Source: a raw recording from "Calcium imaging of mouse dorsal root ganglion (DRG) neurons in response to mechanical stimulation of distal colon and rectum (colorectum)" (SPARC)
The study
The authors remove mouse colorectum with its spinal nerves and T12 to S1 dorsal root ganglia (DRG), keep them connected in 32–34°C Krebs solution, and image the ganglia while the colorectum is stimulated mechanically (distension, mucosal shear) and then chemically. The collection was made to characterise the sensitivity of colorectal afferents and map their positions across DRGs.

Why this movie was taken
It is one of many routine recordings, not chosen for its content. It shows the T13 DRG of a male mouse, 25.8 weeks, zymosan group. VGLUT2 sensory neurons express GCaMP6f (brighter when calcium rises); only a small share of a ganglion's neurons serve the colon. The stimulus, inferred from the file name, is probably graded distension (15 to 60 mmHg); onset times are not recorded. Top: widefield fluorescence, reduced in size. Bottom: same field, aligned, each spot's rise over baseline relative to its surroundings (white 10%), lightly smoothed; it hides field-wide changes, and movement, focus shifts or debris can light it up. 175 frames, 0–34.8 s, one in 12 of 2100 kept, so brief events can be missed. Scale not recorded; the record's pixel size and frame rate do not fit this file.

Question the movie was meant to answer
Does calcium change in any neurons of this ganglion during the recording, and if so where, when and for how long?

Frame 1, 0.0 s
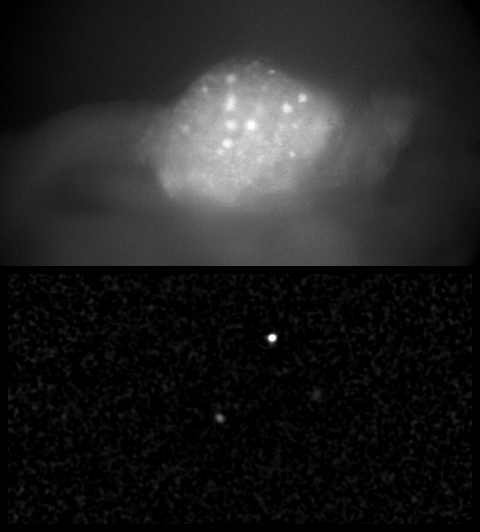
The T13 ganglion holds the cell bodies of sensory neurons whose single axon splits, one branch running to the periphery, here including the colorectum, the other to the spinal cord. When the gut wall is stretched, mechanosensitive endings depolarise and spikes travel up the nerve. As they invade the soma, voltage-gated calcium channels open and GCaMP6f in the VGLUT2 neurons brightens, typically rising quickly and decaying over a second or so as calcium is cleared. The recording probably asks which few neurons respond to graded distension in a zymosan-group mouse, a treatment generally used to inflame and sensitise the colon.

Most of the ganglion is at baseline. The brightest somata in its centre and upper half show no matching rise, so their steady glow probably reflects strong expression, resting calcium or focal depth rather than firing. Calcium already appears raised in a compact, soma-like spot at the ganglion's upper edge, more weakly in one left of centre in its lower half, and only faintly near the end facing the nerve stump on the other side. With onset unknown, these could be spontaneous firing, the tail of earlier activity or an early response; at the edge, movement or debris is also possible. Their time courses should help separate these.

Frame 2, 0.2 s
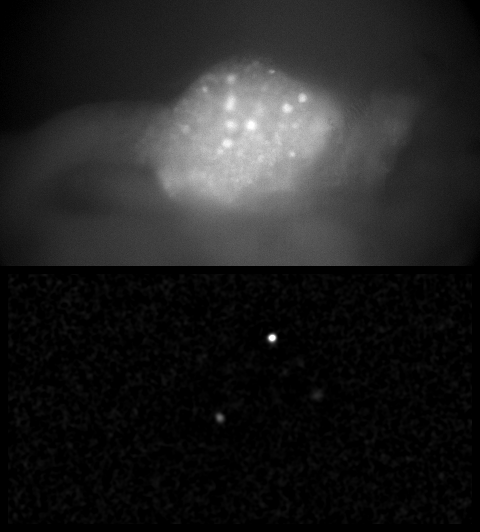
The same three spots keep their raised calcium and no new neuron clearly joins them, so the ganglion has not visibly changed over this 0.2 s. The spot at the upper edge stays above the top of the display range, which would hide a modest rise or fall. The one in the lower half and the faint one toward the far end hold nearly the same level and place.

This persistence argues against single-frame noise, but 0.2 s is too short to tell continued firing from slow calcium clearance after earlier spikes, since large DRG somata often take a second or more to recover. A fixed speck or a small focus offset could also look this steady, especially at the edge. The brightest somata still show no matching rise, in keeping with high resting fluorescence. Nothing yet marks the start of a response to gut stretch.

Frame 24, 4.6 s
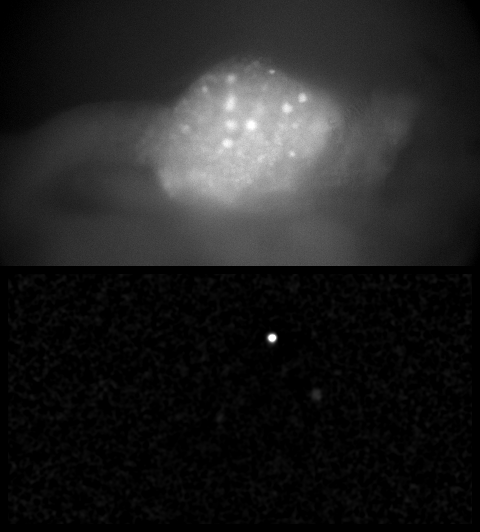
Calcium is falling in the neuron in the ganglion's lower half. Its signal declines steadily, with a time constant of about 2.4 s and no new peaks, to about a quarter of its starting level, and the soma dims in the fluorescence image too. This fits recovery from firing that began before the recording, as pumps and exchangers remove calcium while spikes stop or become sparse. A large calcium load, perhaps buffered by mitochondria, or tapering discharge probably prolongs it.

Other neurons fire. Calcium rises briefly in a soma-sized spot beside the brightest central soma, on the side toward the stump, at about 0.6–1.0 s and is gone by about 1.4 s, as a spike or two would produce. The source facing the stump falls by half by 2.2 s, then more than triples by 3.0 s and stays high, so a blurred, probably deeper neuron there has resumed firing. At the upper edge the speck dims over the first second, brightens to a new high by about 2 s and holds near it. That fluctuation in a fixed place is unlike inert debris and suggests renewed spikes, hidden in the rise map because its display is clipped.

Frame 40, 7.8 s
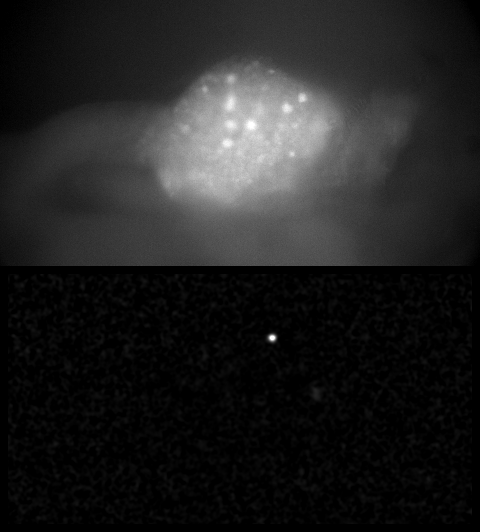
Calcium begins to fall in the source at the upper edge while the neuron facing the stump fires again. At the edge, fluorescence turns down from about 6 s and has lost nearly half of its rise by 7.8 s without moving, and the clipped core shrinks with it. A small or partly hidden neuron could be recovering from prolonged firing. A speck slipping out of focus could fade in the same way, but in another distension recording of this ganglion the same spot rises from baseline and recovers within about 4 s, which favours a neuron.

The stump-facing source dips a little near 5 s, climbs to its highest level at about 6.6 s, then loses half of it by 7.6–7.8 s. A new bout of spikes followed by clearance would explain this, and the change is well above noise.

The neuron in the lower half sinks into background by about 6 s, so its recovery looks complete apart from a trace near 7 s that is too weak to count as firing. Faint signals beside two bright somata weaken or vanish near 5.8 s, just as the ganglion shifts slightly, so they probably report movement.

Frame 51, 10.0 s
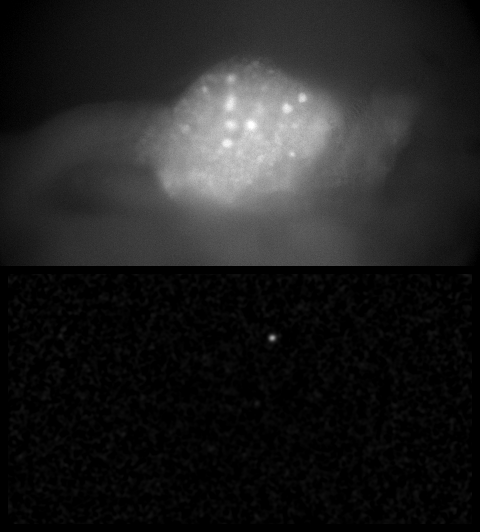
Calcium rises briefly in two neurons close to the brightest central soma. One, on its stump side, lies where a brief rise appeared near 0.8 s. It rises in two steps, at about 8.2 and 8.8 s, to roughly 4% and is nearly gone by 9.6 s, as a spike or short burst followed by another would produce; in lumbosacral ganglia of similar mice one action potential raised GCaMP6f by more than 3% (PMC6513768). The other, just below the bright soma, rises earlier, from about 7.8 s, peaks weakly at 8.2–8.4 s, recovers, and rises slightly again at about 10.0 s. Their separate time courses, and the absence of any tissue shift during them, favour two dim or deeper cells over movement of the bright neighbour, which itself does not brighten.

Calcium keeps falling in the source at the upper edge. Its speck loses about half its remaining signal every 2 s without shifting, which resembles the earlier recovery in the lower-half neuron. Clearance of a large calcium load as firing stops or thins is the likeliest reading, although slow defocus cannot be excluded.

The stump-facing source fades close to noise by about 9.2 s. No group of neurons switches on together, so there is no clear distension response.

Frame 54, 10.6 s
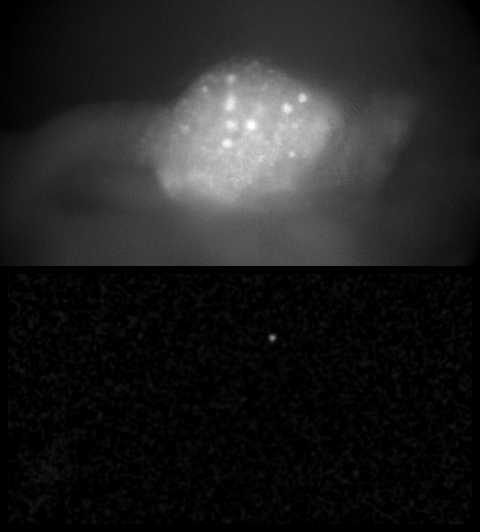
Calcium continues to fall in the source at the ganglion's upper edge, the only strong signal left. It shrinks and dims a little further between 10.0 and 10.6 s without shifting, and no new peak interrupts the decline. This extends the slow recovery already described and suggests that any remaining firing is too sparse to offset calcium clearance, although gradual defocus would look similar.

In the neuron just below the brightest central soma, the small second rise at 10.0 s falls back to noise by 10.6 s, a time course that one or a few spikes could produce. Its neighbour on the stump side, which made the larger rise near 8.8 s, does not fire again. A trace in the lower half, well below the neuron that recovered earlier, flickers at the level of noise and is not evidence of activity.

A faint patch at 10.6 s lies in tissue outside the ganglion, is far broader than a soma, and probably reflects slight movement. No neurons join, so there is still no sign of a distension response.

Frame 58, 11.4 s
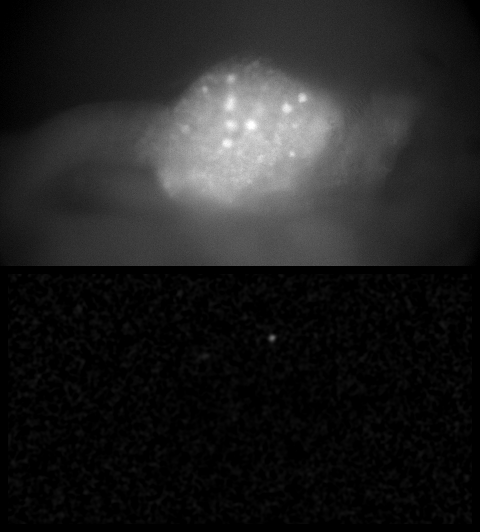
Calcium keeps falling in the source at the ganglion's upper edge. Its signal dims by about a further quarter by 11.4 s without shifting or rebounding, now about 5 s after its decline became clear. So long a tail suits slow clearance of a large calcium load, or firing that is tapering off, better than recovery from one brief burst, although gradual defocus still fits.

A very weak signal over a small, already visible soma near the upper margin, beyond the column of bright somata, is a little clearer at 11.2–11.4 s. It is not a clean onset, because a similar trace has come and gone there since the start. A slow drift of that soma's position, focus or resting fluorescence is therefore more likely than the start of firing.

The broad patch outside the ganglion is gone by 11.0 s, which fits passing movement. The ganglion gives no evidence of a distension response.

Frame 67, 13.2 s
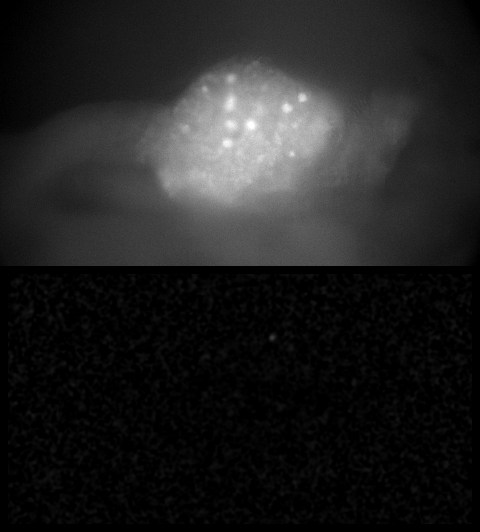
Calcium is still falling in the source at the ganglion's upper edge, now down to a small remnant by 13.2 s. Its signal nearly halves over these 1.8 s, in place and without a rebound. The drop looks smaller than the loss around 9–10 s only because less is left: the decline since about 7 s follows one exponential with a time constant near 3 s. A single steady clearance process in a neuron that has stopped firing would give that course, although gradual defocus could also look smooth.

The weak signal over the small soma near the upper margin neither builds nor clears. It stays at the edge of noise to 13.2 s, which suits slow drift rather than spikes and their recovery.

The bright somata remain steady and no other neuron joins. The ganglion is close to quiet, with still no sign of a distension response.

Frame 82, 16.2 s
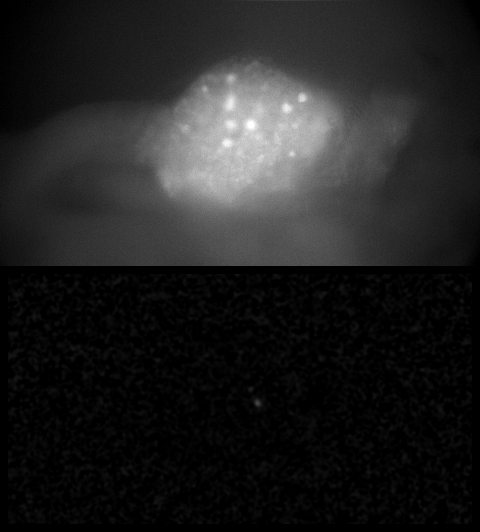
Calcium begins to rise in a neuron just below the brightest central soma, while the source at the ganglion's upper edge completes its decline. The upper-edge source weakens through 14.2 s and is lost in noise by about 14.8 s without rebounding, as expected if clearance has returned calcium to near rest, although gradual defocus remains possible.

The new rise is compact and soma-sized. It starts at about 15.2 s, pauses from 15.6 to 16.0 s and is stronger again at 16.2 s in the same place. Spikes invading a dim or deeper neuron probably open its calcium channels, and stepwise growth over 1 s suggests repeated firing rather than one spike. It sits where the weaker of the two central spots rose at about 8.3 and 10.0 s, so the same cell is firing again, more strongly; the larger rise near 8.8 s came from a different neighbour, which is quiet now. A fainter spot appears over the bright soma at 16.2 s, but the ganglion does not shift and the other bright somata show no matching signals, which favours local calcium. One cell cannot establish a distension response.

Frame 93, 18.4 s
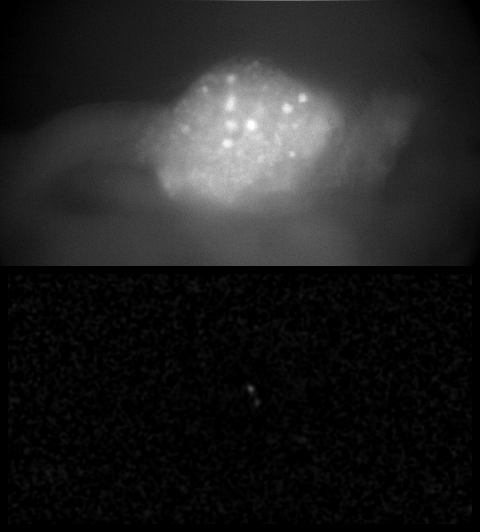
Calcium rises in a second source, at the brightest central soma, while the neuron just below it begins to recover. The lower cell peaks around 16.6 s, holds a shoulder to about 17.4 s and falls to a weak trace by 18.0 s, suggesting that its firing has thinned and clearance exceeds entry, though it turns up slightly by 18.4 s. The bright soma, only a faint spot at 16.2 s, overtakes it by about 16.8 s, peaks at about 17.2 s and loses roughly a quarter of its rise by 18.4 s. It recovers more slowly than its neighbour, so spikes probably continue there or its calcium clears more slowly.

Neither source drifts, and the other bright somata show no matching signals. Two staggered time courses therefore favour two neighbouring neurons over tissue movement. The faint spot over the bright soma in my last note now looks like the start of this rise.

The delay of about 1 s between them might reflect different thresholds to a shared input, cross-excitation between neighbours or coincidence. With only two weak responders and no known onset, a distension response remains unproven.

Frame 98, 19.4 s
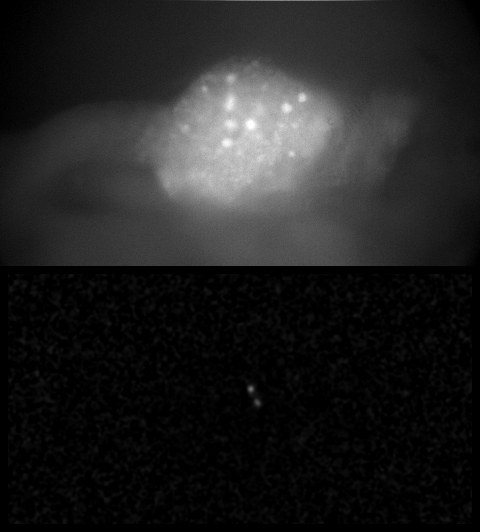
Calcium climbs again in both central neurons. In the cell just below the brightest soma, the weak trace holds through 18.8 s, then strengthens from about 19.0 s to 19.4 s without moving. New spikes are probably reopening its calcium channels, so this is a second bout of firing after an incomplete recovery. At the bright soma, calcium regains by 19.4 s the quarter it had lost, so its discharge has probably quickened again too.

Both rising together is what a shared input or coupling between neighbours could produce. The ganglion shifts slightly at about 18.5 s, but both signals go on climbing after it settles and the other bright somata show no matching rise, so movement is unlikely to explain them.

A faint patch near the ganglion's lower margin, toward the stump, appears at about 17.6 s, peaks near 18.8 s and fades by 19.4 s. It is broader than a soma and close to noise; a deep neuron firing briefly is possible, but so is the tissue shift. Two active cells still do not establish a distension response.

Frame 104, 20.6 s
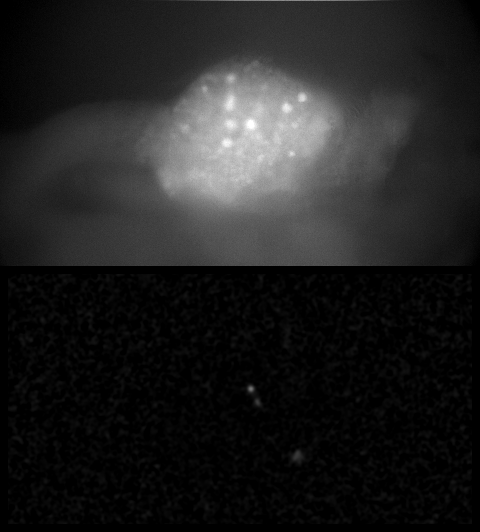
A new rise emerges at the ganglion's blurred lower margin, toward the stump, while the two central neurons pass their second peak. The margin signal starts at about 20.0 s and strengthens steadily through 20.6 s. A deep, out-of-focus neuron starting to fire would produce this, its light spread by the tissue into a patch broader than the central sources. A faint streak appears at the opposite margin from 20.4 s, but the ganglion does not shift as the patch grows, so calcium is the likelier cause. In another recording of this ganglion, with shear along the colon lining, the same place rises and recovers over tens of seconds, as a neuron would.

The cell below the brightest soma holds its second rise until about 19.6 s and loses about a quarter of it by 20.2 s, then stays level, as expected if its firing has slowed rather than stopped. The bright soma reaches its highest level so far at about 20.0 s and is nearly as high at 20.6 s, more than 3 s after it overtook its neighbour. A distension response remains unproven.

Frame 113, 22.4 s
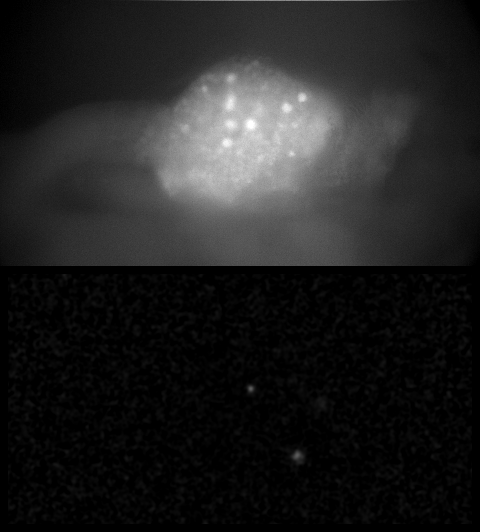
Calcium builds in the source at the ganglion's blurred lower margin, which is now at least as strong as the brightest central soma. It climbs in place to a plateau at about 21.4 s and stays there through 22.4 s, with a more compact core. The faint streak at the opposite margin has gone, which further favours a deep, out-of-focus neuron over tissue movement. A rise lasting about 1.5 s and then held suggests repeated spikes, with calcium entry first outpacing clearance and then matching it.

The neuron below the brightest central soma finishes its second recovery, close to noise by about 22 s. The bright soma itself is still raised but about a fifth weaker, probably because its discharge is thinning.

A very faint, broad patch emerges from about 21.8 s near the end facing the stump. It lies about one soma's width from the stump-facing source that was active until about 9 s, so it is more likely a neighbouring deep neuron than the same one. Activity remains staggered across a few cells, so a shared distension response is unproven.

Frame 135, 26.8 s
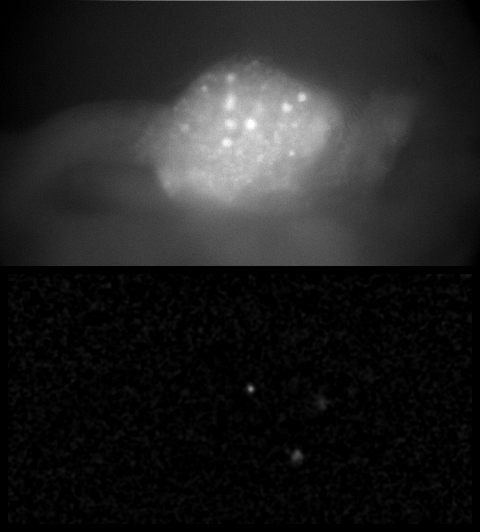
Calcium rises again in the brightest central soma, so any thinning of its discharge was temporary. Its signal dips until about 24 s, strengthens from about 24.4 s and peaks near 26.2 s at about one and a half times its 22.4 s level. Renewed or faster firing probably keeps calcium entry ahead of clearance.

The neuron just below behaves differently. It makes short rises at about 23.2 s and 24.4–25.4 s, returning near baseline between them and again by 26.8 s while its neighbour stays high. Bouts separated by recovery would explain this. A third cell, on the stump side of the bright soma, rises for well under a second around 26.2 s, in the place that signalled near 0.8 and 8.8 s. A spike or two in the same dim neuron is the likely cause. The ganglion shifts slightly near 23.5 and 25 s, but these changes do not step with it.

The lower-margin source holds steady, and the broad patch near the end facing the stump has strengthened. Slowly adapting afferents under maintained stretch could stay active this long, but the onsets are staggered, and slight refocusing could help sustain the blurred signals.

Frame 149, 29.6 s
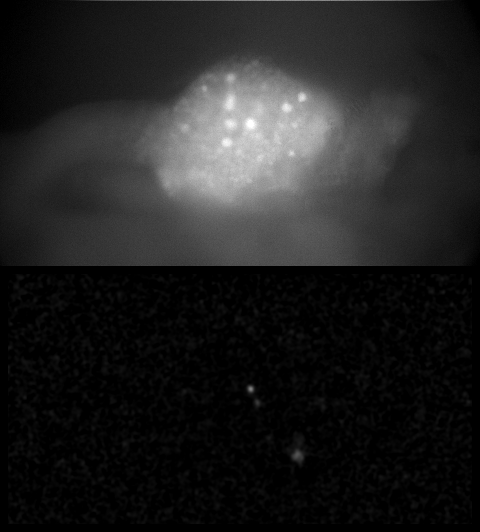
Calcium rises yet again in the neuron just below the brightest central soma. It goes from background at 27.2 s to a clear signal by 27.8 s, holds to about 28.4 s, falls to less than half by 29.2 s and turns up again by 29.6 s before recovery is complete. Its bouts have come roughly 1.5–3.5 s apart, so the cell probably fires in short, irregular groups of spikes with clearance between them. Spontaneous bursting or intermittent input, perhaps from gut contractions, could drive it. The brightest soma stays raised throughout, as sustained discharge would predict.

The broad patch near the end facing the stump fades from about 28.2 s and is barely above noise by 29.6 s, while the lower-margin source persists. These opposite trends argue against one slow refocusing as the cause of both, although tilting tissue could still produce them. A faint extension appears on the inner side of the lower-margin source from about 28.6 s and remains at 29.6 s. It lies close to the faint patch that flickered there around 18.8 s, so a second deep neuron may be active again, but scattered light or local movement is possible. Activity stays staggered, so a shared distension response remains unproven.

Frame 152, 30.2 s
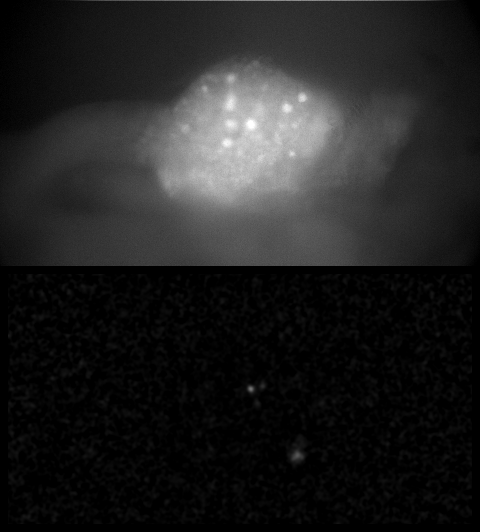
Calcium rises again in the neuron beside the brightest central soma on the side toward the nerve stump. The spot is near background through 30.0 s and is clear at 30.2 s, separate from the other two central sources and about soma-sized. It sits where brief rises appeared near 0.8, 8.8 and 26.2 s, so one dim or deeper cell that fires only occasionally is the likely source. So abrupt an onset suits GCaMP6f reporting a spike or two. The ganglion shifts slightly at 30.0 s, just before it, which could contribute this time, but the larger event near 8.8 s came without any shift.

The bright soma stays raised, consistent with continuing discharge, while the neuron below it falls from its small rise at 29.6 s to half that level as clearance outpaces entry. The lower-margin source and its faint inner extension persist nearly unchanged. Three neighbouring cells are now active in three patterns, sustained, bursting and occasional, which is not what one shared distension response would show.

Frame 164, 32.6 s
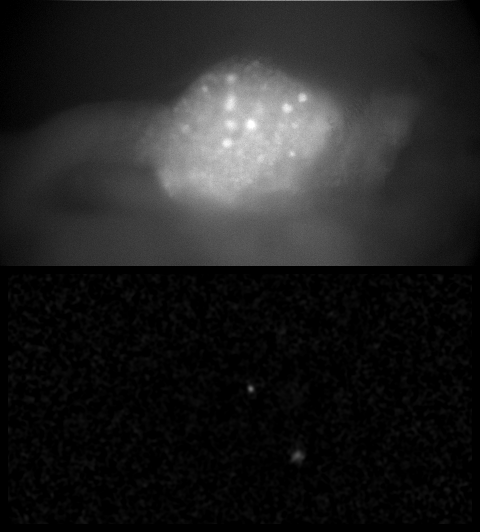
Calcium falls back in the occasional neuron on the stump side of the brightest central soma. Its signal peaks at about 30.4 s, is already weaker at 30.6 s and approaches noise by 31.0 s, without drifting. An abrupt rise followed by decay within a second is what GCaMP6f would show after one or a few spikes, and it repeats the shape of this cell's earlier events, so firing is more likely than movement. The neuron below also finishes its recovery, by about 30.6 s, with no new bout since.

The brightest soma stays raised but is somewhat weaker by 32.6 s. Its discharge may be slowing, though earlier dips there reversed. The lower-margin source holds its level, while its inner extension brightens briefly near 31 s and fades by about 32.2 s. That separation suits a second deep cell recovering beside one that keeps firing, though scattered light or slight refocusing remains possible. Activity is thinning without any coordinated offset that would mark the end of a distension step.

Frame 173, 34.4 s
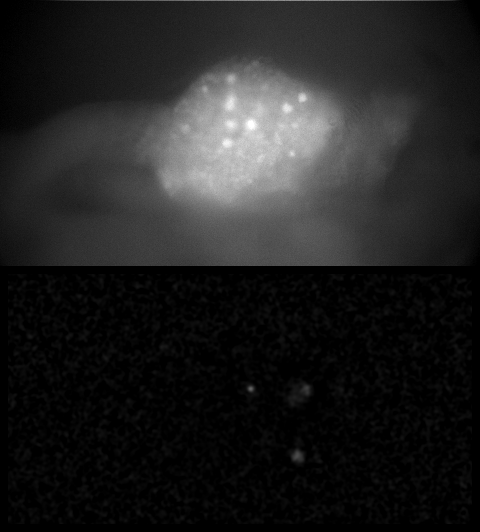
Calcium rises in the part of the ganglion facing the nerve stump. A faint, broad signal builds from about 32.4 s, and a more compact core on its outer side starts at about 33.8 s and strengthens in every frame to 34.4 s. Both lie up to two soma widths inward from the diffuse patch that faded by 29.6 s, so different deep neurons are probably active. A cell seen through scattering tissue could gain calcium slowly as sparse spikes accumulate, while the core suggests faster firing in a second, perhaps shallower cell. In other recordings of this ganglion the core's position also rises and recovers, which favours a neuron over refocusing.

The brightest central soma keeps losing signal but remains raised, as expected if its discharge is slowing and clearance is gaining. The lower-margin source holds steady, so one focus change does not easily explain all three. The neuron below the bright soma shows no clear bout, now silent about as long as its longest earlier gap. Activity remains staggered, and a shared distension response is still unproven.

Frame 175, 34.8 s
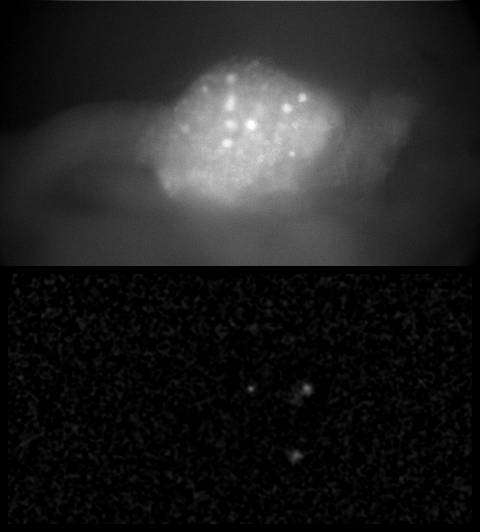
Calcium keeps climbing in the compact core facing the nerve stump, while the diffuse signal on its inner side roughly holds. The core nearly doubles between 34.4 and 34.8 s without moving, so one cell is probably firing repeatedly and gaining calcium much faster than its neighbour. No distinct bright soma matches the core, so the cell may be dim or deep. The ganglion stays in focus, and the coarser noise at 34.8 s is an effect of the movie's end, so refocusing is a weak alternative.

The brightest central soma and lower-margin source stay raised as the recording ends, so their recovery is never seen. Over the whole recording, calcium probably changes in about nine neurons, through slow recoveries, repeated short bouts, rare brief events and elevations lasting many seconds. Their staggered timing suits spontaneous firing or differing thresholds to gut input, and without a stimulus record none can be assigned to distension or identified as a colorectal afferent.

